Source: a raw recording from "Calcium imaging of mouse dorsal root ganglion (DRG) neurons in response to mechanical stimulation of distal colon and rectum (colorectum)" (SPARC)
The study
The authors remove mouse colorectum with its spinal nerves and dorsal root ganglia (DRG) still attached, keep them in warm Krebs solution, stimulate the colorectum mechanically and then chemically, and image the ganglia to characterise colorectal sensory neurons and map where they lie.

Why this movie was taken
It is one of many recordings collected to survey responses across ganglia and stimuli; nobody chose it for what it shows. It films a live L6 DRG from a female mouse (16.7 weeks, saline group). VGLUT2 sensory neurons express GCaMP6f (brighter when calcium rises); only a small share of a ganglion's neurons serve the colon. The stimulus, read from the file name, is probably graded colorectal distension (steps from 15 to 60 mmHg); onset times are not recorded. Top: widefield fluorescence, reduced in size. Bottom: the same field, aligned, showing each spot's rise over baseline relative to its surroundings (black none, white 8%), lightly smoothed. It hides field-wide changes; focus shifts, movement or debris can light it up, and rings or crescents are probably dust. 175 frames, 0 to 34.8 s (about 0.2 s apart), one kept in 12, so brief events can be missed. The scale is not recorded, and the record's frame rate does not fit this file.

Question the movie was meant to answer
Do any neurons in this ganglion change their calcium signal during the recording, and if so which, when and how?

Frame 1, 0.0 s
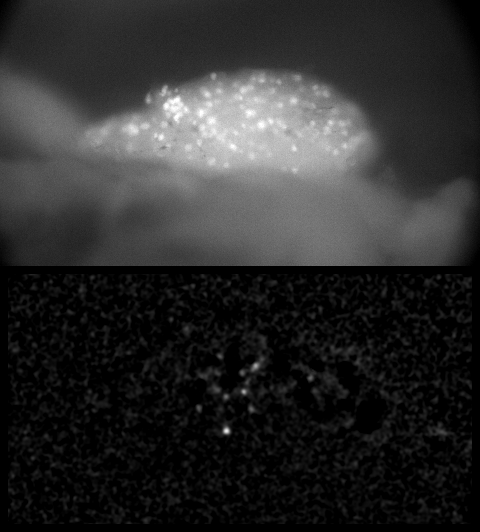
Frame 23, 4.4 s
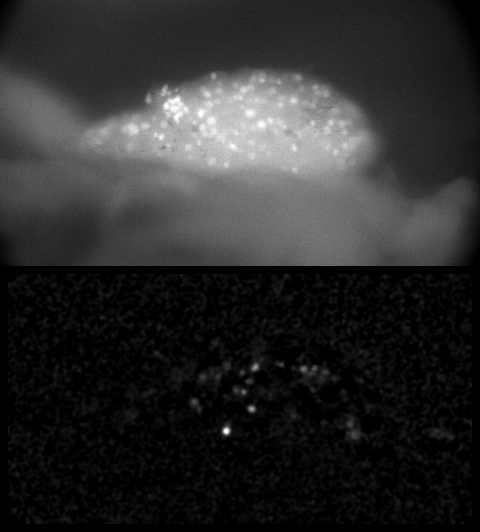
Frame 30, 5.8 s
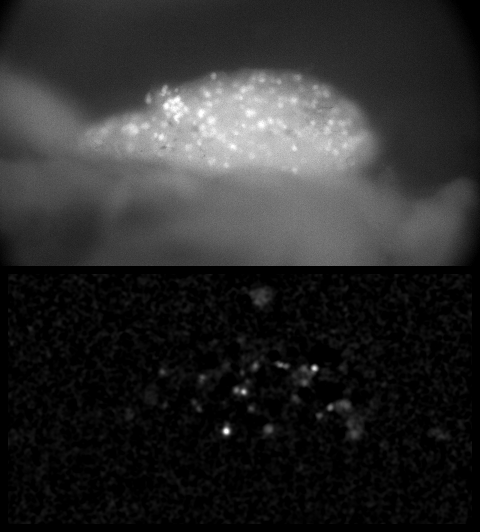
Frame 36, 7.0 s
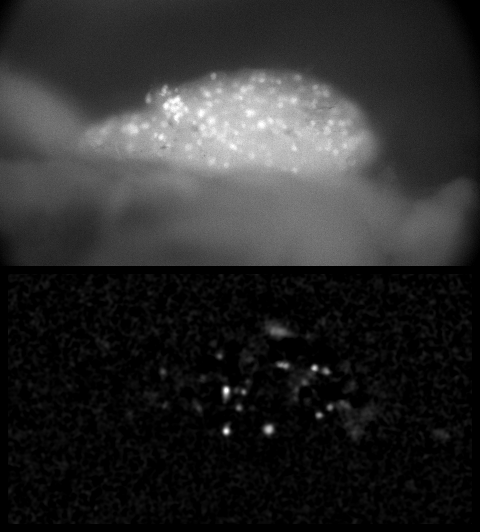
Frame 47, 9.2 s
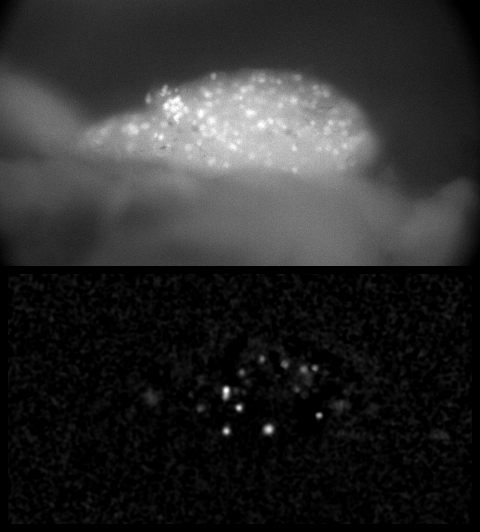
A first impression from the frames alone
A neuron active mainly before the first step and after the last one. In the frames this soma is among the brightest during the first 4 s. It dims around the first displacement and is absent or weak through all four steps and the gaps between them. It reappears faintly at 28.8-29.8 s, just after the fourth release, and is bright from 31.6 s to the end, with the same tailed outline it had at the start. The notes treat the two episodes separately. Together they could mean ongoing firing that is suppressed while the gut is being distended, or an afferent from another target whose activity resumes. The main alternatives are a U-shaped residual from the baseline correction and a rest focal plane regained only at the two ends. A plain position effect is weakened because the ganglion lies near rest at 9.8, 16.4 and 22.8 s without this cell lighting. Its dimming also began at about 3.6 s, before the first movement, which weakens a strict stimulus link.

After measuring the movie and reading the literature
One neuron's quiet spell not tied to distension
One nerve cell really is brightest before and after a series of colon distensions, but it also starts up during two of the four and did not repeat the pattern in the two other recordings where it is seen, so it more likely turns on and off on its own schedule, although the cause was not tested.

Limits first. No movie available here removes the stimulus, blocks the nerve or shuffles the steps, so why this cell switches on and off is untested. A further check also weakened my first reading: random time shifts of the 17-18 somata not strongly step-locked reproduce both the strength of the anti-correlation and the bright ends together in only about 2% of trials, and less with stricter pools. The pattern was picked after the fact, but chance timing is not a comfortable account.

The cell is real. In raw fluorescence one soma in the middle of the L6 ganglion sits about 12% above its quiet level for the first 4 s, falls to a floor by about 9 s, and is about 10% up at the end, while tissue around it stays nearly flat. None of 107 control spots shows as large an ends-versus-middle difference. Unaligned centre counts show it, so alignment, baseline correction and surround subtraction did not make it. Between steps the ganglion returns to a nearly identical image with the cell still dark. One frame in 12 was kept, so brief firing in the quiet period could be missed.

The strict claim, active only outside distension, fails. Two of four steps contain an onset: mid-step 2, and at frame 138 inside step 4, before release at frame 143, both with the tissue still. Dimming starts at frames 20-21, before the displacement and before the five responders measured. Against my reading, the signal dips after steps 3 and 4 begin, though it recovers within step 3, and two other weaker spots also fall somewhat during the steps.

Two other movies show an active soma within 0.7 px of the expected place, where chance gives about 1% each. Neither repeats the pattern: in distension run lyr2_2 it ignores the first step, fades in the second and never returns; in shear run lyr1_4_S it starts near 5 s, possibly with flow, then has further bouts. Three movies show nothing there, perhaps because of focus. That lyr2_2 is a separate run is likely, not proved.

I put intermittent activity unrelated to distension at about 62%, another peripheral drive at 20%, and suppression by distension at 15%. What is seen is the calcium signal and its timing in one cell; firing, spontaneity and suppression are inferred. The nearest opened paper, PMC11017743, reports spontaneous calcium activity in about 10% of DRG neurons in control mice in vivo. The source paper classifies only positive evoked responses in the text read. What remains new is a single cell with a suggestive, unrepeated schedule.

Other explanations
1. Ongoing firing suppressed by distension, perhaps with slow recovery: about 0.15. For: r about -0.7; joint surrogate about 2% or less; dips after the onset of steps 3 and 4; lyr2_2 fades from about step 2 onset. Against: onsets inside 2 of 4 steps; dimming starts before step 1; restart before release; no full rebound in 3 gaps; lyr2_2 ignores step 1 and never returns.
2. Afferent of another target, or driven by residual flow, movement or gut motility: about 0.2. For: in shear lyr1_4_S its first rise (frames 26-29) comes with or just after a small movement at frames 24-26. Against: one coincidence; later bouts have no matching displacement; shear lyr2_3_S shows nothing, possibly out of plane.
3. Focus or position artefact: about 0.02. Rest-position gap images correlate 0.998-0.999 with the start while the cell is dark; both in-step onsets occur at constant position.
4. Baseline-correction residual, bleaching or surround subtraction: about 0.01. Raw centre counts show it and the annulus is nearly flat.

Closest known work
Nearest, opened in part: PMC11017743, in vivo GCaMP6s in mouse L4 DRG, spontaneous calcium activity in about 10% of control neurons and 32% after CFA. Same: intermittent calcium activity in single DRG somata. Differs: in vivo, limb afferents, lidocaine-verified, which is not possible here. Left as new: only one L6 soma, ex vivo, whose silence overlaps a distension series; not a new phenomenon.
PMC6513768 (opened in part): same preparation type and 5 s steps; the parts read classify evoked responders only. 
PMC7991386 (opened): same preparation and stimuli; evoked cells only. 
PMC12140901 (not opened, abstract opening): clustered spontaneous firing after nerve injury; differs in being clustered and injury-related. 
Two searches for distension-suppressed or resting visceral afferent discharge showed no direct match in returned titles and openings.

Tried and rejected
Display processing: the bottom panel (baseline and surround subtraction, smoothing, clipping at zero) could exaggerate a U shape, but raw unaligned centre counts show it. Interpolation at restart: raw pixels with fixed ROI show the same rise. Keeping one frame in 12 can hide brief events and limits timing to 0.2 s; it could not create changes lasting many frames, but single spikes in the quiet period may be missed. Focus or position: gap images match rest. Saturation: ROI maximum 243.
Other negatively step-correlated spots: 8 of 11 spots with r<-0.5 are surround artefacts (their raw centres rise with the steps, r +0.8 to +0.9); the target and two weaker spots, (115,248) and (123,216), have centres that really fall (r -0.65, -0.30, -0.47). These two mildly favour shared suppression or shared drift and were not followed further. 
Negative circular-shift results at p<0.05 were 15% of spots in main and 19% in lyr2_2, above 5%, probably inflated by the same artefact.
lyr2_2 as a simultaneous second plane of this run: plateau jitter correlates only 0.11 and unlocked cell (164,226) does not match (0.05); step-locked cells correlate 0.89 and 0.62, and unlocked (148,319) gives 0.64, which goes against separate runs. Treated as a different run, not proved.

